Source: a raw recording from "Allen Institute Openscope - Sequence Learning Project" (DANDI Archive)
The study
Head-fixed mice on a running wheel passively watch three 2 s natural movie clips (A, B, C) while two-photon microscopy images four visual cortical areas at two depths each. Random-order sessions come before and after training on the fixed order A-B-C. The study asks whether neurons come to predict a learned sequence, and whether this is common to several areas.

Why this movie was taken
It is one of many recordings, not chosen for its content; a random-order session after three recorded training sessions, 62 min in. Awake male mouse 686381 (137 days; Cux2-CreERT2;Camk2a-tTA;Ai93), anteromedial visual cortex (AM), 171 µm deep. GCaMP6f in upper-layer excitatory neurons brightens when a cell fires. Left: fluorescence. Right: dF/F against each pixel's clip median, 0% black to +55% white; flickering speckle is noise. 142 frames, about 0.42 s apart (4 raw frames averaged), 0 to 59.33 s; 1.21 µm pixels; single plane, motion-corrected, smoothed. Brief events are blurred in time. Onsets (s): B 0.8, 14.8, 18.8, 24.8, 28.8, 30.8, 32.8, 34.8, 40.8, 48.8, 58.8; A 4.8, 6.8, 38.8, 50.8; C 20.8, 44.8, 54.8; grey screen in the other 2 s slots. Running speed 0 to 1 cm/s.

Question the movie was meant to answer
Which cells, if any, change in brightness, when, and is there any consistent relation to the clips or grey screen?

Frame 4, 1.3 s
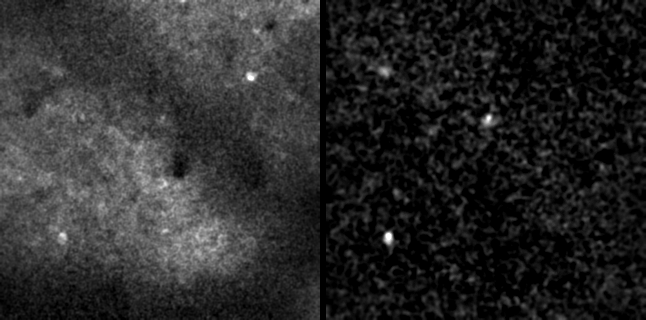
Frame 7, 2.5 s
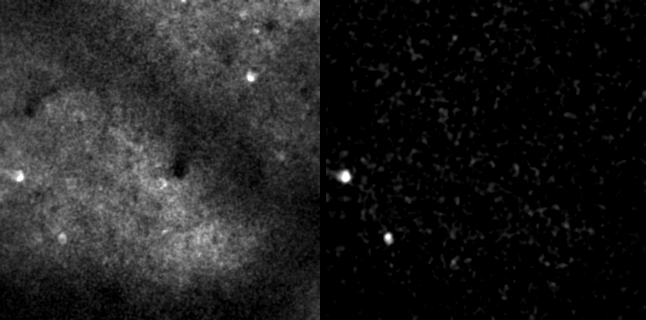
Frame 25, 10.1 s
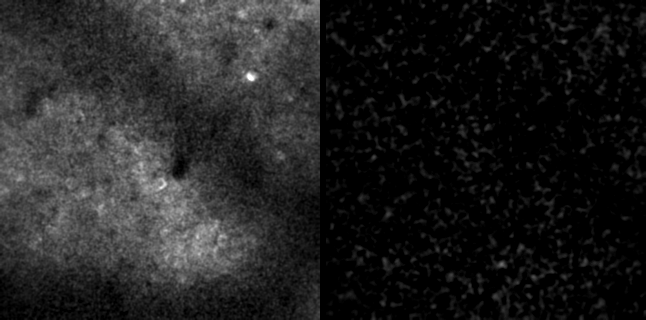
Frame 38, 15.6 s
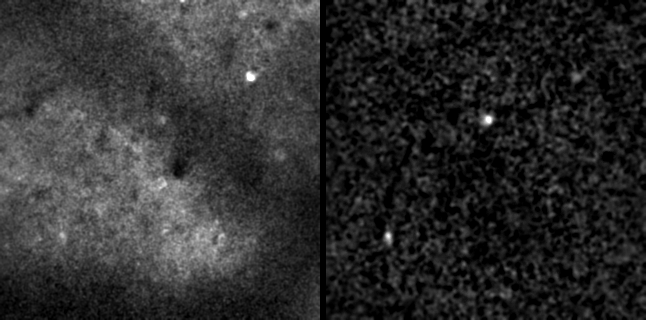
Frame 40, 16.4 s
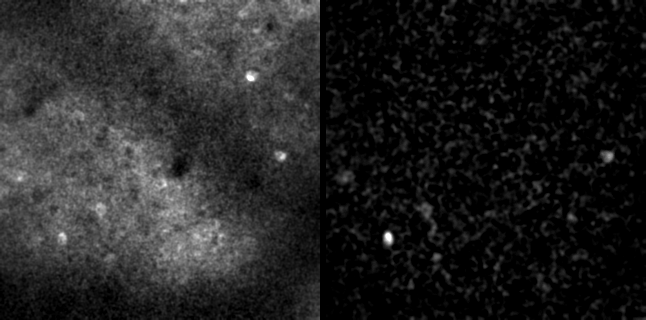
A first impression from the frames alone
Three separate cells divide clip B into early, middle and late firing, whatever came before it. In the frames the early structure lights at about 0.2 to 1 s, the lower-left neuron usually peaks at 1 to 1.7 s, and the left-edge neuron comes last in all ten complete B's. The order holds when B follows grey, another B or A, so a grey-to-movie onset response cannot explain it. Sparse, time-locked firing to natural movies is known in visual cortex. The unusual part is how reliably so few cells cover a 2 s clip in a higher area. It is inferred that each cell follows a different moment of the content; an elapsed-time code started by B's opening is not excluded. My notes record similar preferences at matching places 18 days earlier, which would make them stable.

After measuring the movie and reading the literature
Three visual neurons mark successive parts of a clip
In one minute of recording, three brain cells of a mouse fired mostly near the start, middle and end of one two-second film clip and hardly at all otherwise, which is how visual neurons are already known to respond to films.

The tests that would separate film content from time since the clip began (B scrambled, reversed, cut or started midway) cannot be run here, nor can a full-session average. The cause is therefore inferred.

What is seen is clear. In one minute of AM recording from an almost still mouse, three soma-sized spots respond to clip B on 9, 10 and 10 of 10 complete presentations. Apart from one event of the lower-left cell in grey, they are silent during A, C and grey. Mean onsets are about 0.55, 0.93 and 1.85 s. Motion, running and neuropil do not explain this. Four-frame averaging blurs timing and causes ties, but a same-latency null on this frame grid did not reproduce the order.

The claim must be narrowed. With one common window and decay removed, early-middle-late order holds on 7 of 7 B's after grey or A, but on 0 of 3 B's after another B: twice the late cell's glow carries over from the previous clip, although its new rise still comes late, and once the early cell nearly fails. Only one B followed A and none followed C. 'Whatever came before it' is therefore not established. The responses also overlap, so the cells cover the clip rather than divide it.

In the same field 18 days earlier, registered positions respond to B at similar phases (matched set p = 0.003 against other pairings). They do so weakly, on 5, 3 and 7 of 10 B's, and order could be tested on only one. The lower-left cell is matched better by another ROI. This fits stable timing with changed gain for three cells, not for AM generally. That session was already well into training, so it says nothing about training.

Few cells covering a clip is not unusual. Five ROIs in this field lock to A at different moments (4 trials), and cells covering A in averages appear in 3 of the 5 other movies; 2 show little or none. Fixed latencies alone give a constant order, and latencies and amplitudes show no linkage, in samples of 9 or 10.

A generic onset or offset response is unlikely, though a B-specific offset part in the late cell is excluded on only 2 of 10 B's. An elapsed-time series remains possible. The nearest opened paper, PMC8397750, already describes brief, latency-ordered movie episodes with stable timing and changing gain in V1; PMC10619982 shows movie-tuning in AM-PM. Only the setting is new. No source paper was found.

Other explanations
1. Elapsed-time or learned chain started by B's opening (about 9%). For: fixed latencies, three recorded training sessions. Against: LL and LE fire on the one B when E nearly fails (34.8 s), but that is one event and other, unseen cells could start a chain. Phases were present on day 119, repeats 379-389 of the first recorded training session, which is not a naive baseline. Not excluded.

2. Generic onset or offset response (under 3%). Against: none after 4 A, 3 C or 12 grey slots. LE is already rising (0.29, 0.16; MAD 0.03) in frames ending before B ends on 2 of 10 B's. On the other 8 the frame grid cannot decide, so a B-specific offset component in LE remains open.

3. Running or image motion (under 2%). Speed 0-1 cm/s, shift at most 0.2 px. Eye movements locked to B are untested.

4. Processing of the raw data (under 1% for the selectivity). Four-frame averaging limits timing to 0.42 s and causes the peak ties; it could not create B selectivity, and a same-latency null on this grid did not reproduce the order. Timestamps are assumed to mark window starts, so absolute latencies may be off by about 0.2 s, relative ones not. dF/F came from the raw panel with local background removed; no duplicate frames; LL and LE clip the display at peak, affecting amplitude. Single plane, so no projection. The one-minute excerpt could overstate reliability; this is untested.

5. Selection of three conspicuous cells (real; narrows the claim). Unselected B-locked ROIs in 15030 spread from 0.2 to 2.0 s.

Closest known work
Nearest opened: PMC8397750 (Xia 2021). Mouse V1 L2/3 cells respond to a 30 s movie in brief, overlapping spiking episodes (median about 0.6 s), ordered by latency in the Fig. 2b caption, with stable timing and unstable gain over weeks. Same: fixed phases with changed amplitude across 18 days. Differs: V1, GCaMP6s, 30 s movie, no random clip order.

PMC10619982 (Purandare & Mehta 2023; opened): 97% of AM-PM units are movie-tuned, tuning persists in immobile mice, and scrambling frames did not abolish visual-cortex selectivity. Same: area AM, fixed movie segments. Differs: Neuropixels, 30 s movie, no clip training.

PMC8397766 (Marks & Goard 2021; passages read): V1 movie response events appear and disappear over weeks. Differs: V1, stresses drift.

PMC10849505 (abstract only): learned timing and omission activity in V1; closest to the elapsed-time rival.

Left as new: only the setting (a 2 s clip in random order, AM, three cells in one mouse), not the kind of response.

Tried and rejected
A first unbiased search (maximum over labels) missed the three visible B cells because three C trials inflated its null; replaced by explained variance, which finds all three. Cell-specific centroid windows gave 10/10 order and are replaced by a common window: 7/9. Steepest rise missed LL on 5 of 10 B's. In one common window without decay correction, LL<LE was lost on at least one B to carry-over. Linkage between cells: no correlation found. ROI (280,156) passed the locking test but reached threshold on 0/10 B's, so it is not counted as a clean B cell.

